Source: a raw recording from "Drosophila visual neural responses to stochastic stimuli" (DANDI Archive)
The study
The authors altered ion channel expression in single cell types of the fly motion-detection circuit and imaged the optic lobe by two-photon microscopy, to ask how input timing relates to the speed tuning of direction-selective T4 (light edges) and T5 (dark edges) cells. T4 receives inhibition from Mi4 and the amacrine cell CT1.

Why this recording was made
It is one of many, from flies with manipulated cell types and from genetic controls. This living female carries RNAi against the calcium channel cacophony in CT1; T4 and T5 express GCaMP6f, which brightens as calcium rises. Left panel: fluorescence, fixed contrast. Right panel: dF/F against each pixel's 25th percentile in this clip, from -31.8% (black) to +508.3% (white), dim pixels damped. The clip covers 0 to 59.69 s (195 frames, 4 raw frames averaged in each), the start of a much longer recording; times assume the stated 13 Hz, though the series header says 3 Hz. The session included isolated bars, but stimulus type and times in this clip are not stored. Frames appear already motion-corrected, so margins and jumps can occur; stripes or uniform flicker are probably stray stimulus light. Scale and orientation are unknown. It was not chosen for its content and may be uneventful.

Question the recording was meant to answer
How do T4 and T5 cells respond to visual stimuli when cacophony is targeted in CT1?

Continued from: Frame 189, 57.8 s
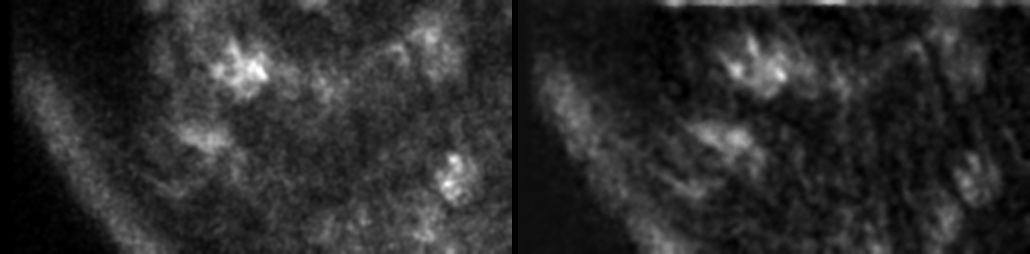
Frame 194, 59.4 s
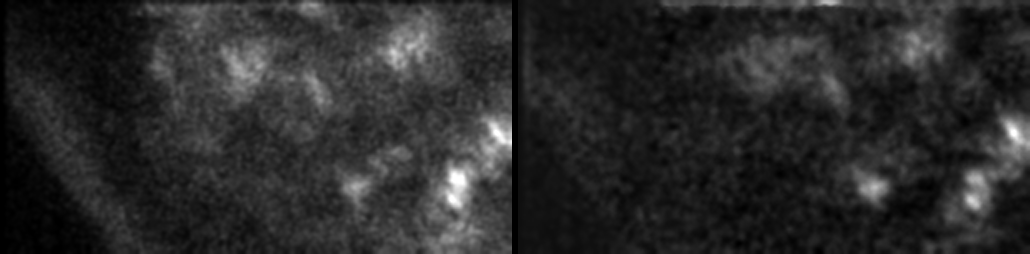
Calcium entry passes across the T4/T5 population from the tissue-edge side to the opposite side. The edge band and the lower of its two facing clusters lose calcium steadily and are near baseline by 59.4 s. The upper cluster and a short process beside it stay strong until 58.5 s, then fade, while the next group along the row is strongest at 58.5–59.1 s. On the opposite side, the compact group rises from about 85% to 145% dF/F between 57.8 and 58.5 s, so its calcium rise, moderate at 57.8 s, is now convincing. A new site and its oblique process appear from 58.5 s, and a neighbour at the margin becomes intense by 59.1 s.

This order, edge band, then upper row, then opposite side and margin, most closely repeats 8.3–10.8 s, including the strong margin site, and more loosely 32.6–33.8 s. The same moving stimulus was therefore probably shown again. Small tissue shifts do not explain such opposite, staggered changes. The clip is nearly over with these last groups still active, and without stimulus timing it cannot show how CT1 knockdown alters tuning.

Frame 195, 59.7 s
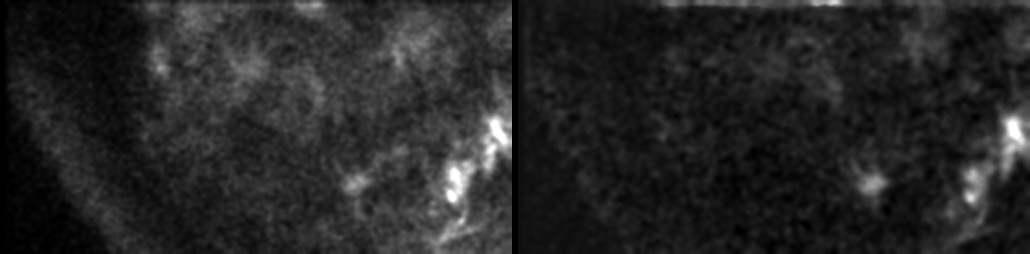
Activity in the T4/T5 population is now concentrated on the opposite side, as the upper row finishes its response. The row's last active group and the weaker processes behind it lose about half of their remaining signal within 0.3 s, as expected when input has moved on and calcium is being cleared. On the opposite side, the margin site becomes brighter and longer in dF/F, and an active process now extends from it toward the compact group. The compact group changes little, while the smaller site nearby dims slightly and its oblique process fades. Calcium entry is therefore still growing at the margin, which fits a stimulus reaching the last neighbours in this chain.

Sharper focus probably exaggerates this. A thin, branching neurite emerges beside the compact group with only modest dF/F, and another patch near the tissue-edge side sharpens without a clear dF/F rise. The clip ends before the response decays, so its duration, and CT1's influence on it, remain unknown.

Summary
T4 and T5 dendrites compare differently timed inputs from neighbouring points in space; motion in the preferred direction excites them, calcium enters and GCaMP6f brightens. CT1 normally supplies column-by-column inhibition. In this CT1-knockdown fly most T4/T5 processes rest at low calcium between two kinds of event. Broad openings begin at about 8.3, 32.6 and 56.9 s, recruiting the tissue-edge band, the upper row and the opposite side; at 8–11 s individual sites stay active for nearly two seconds. Brief waves then cross several groups in parallel, each strong site usually active for about 0.6 s: at 11.7–12.9 and 23.4–24.9 s away from the tissue-edge side, and at 34.5–35.7 and 46.2–47.4 s back toward it. The edge band joins the first and third waves but not the second and fourth. Weaker local responses fill the gaps, including one at 37.2–37.8 s. Moving bars or edges crossing retinotopic maps, shown in opposite directions, probably explain the waves. Wave sites halve their signal in about 0.4 s, if 13 Hz is correct, as clearance and GCaMP6f kinetics would allow.

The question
Partly. With cacophony targeted in CT1, T4/T5 processes still respond strongly, locally and in sequence to what is almost certainly a visual stimulus: five other flies, two with the same knockdown and three genetic controls, rise and fall at nearly the same times. In both other knockdown flies and at least one control, the 34–36 s wave clearly matches the 11–13 s wave run backwards. The knockdown therefore neither silences the pathway nor leaves it persistently active, and leaves the overall timing of responses similar. Whether it changes response size, direction selectivity or speed tuning cannot be read here: stimulus identity and speed are missing, imaging planes and movement differ between flies, the full recordings are far longer, and the loss of cacophony is not shown. T4 cannot be separated from T5 with certainty.

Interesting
1. Waves reverse direction. In the edge band, deep clusters and upper row the order at 34.5–35.7 s is the reverse of 11.1–13.2 s, and the same row arbor is recruited early in one and last in the other. That the order reverses is nearly certain; that the stimulus reversed is very likely. Whether different direction layers carry the two waves is unknown; averaging many passes with the stimulus log would show it.

2. The edge band is strong in two waves (250–330% dF/F) and silent in the other two (about 15% or less). A similar band behaves likewise in another knockdown fly and, less strongly, in a control. Light edges driving T4 dendrites in the band and dark edges driving only T5 elsewhere would fit, but a different stimulus type or position is possible. T4-only or T5-only labelling would test it.

3. Positions along the edge band match positions among the deep clusters, in the waves and in weaker pairs (16.0, 28.6 s). They could be matching maps or dendrites and terminals of the same T4 cells. Co-activation is fairly certain; the link is not. Sparse labelling with receptive-field mapping would test it.

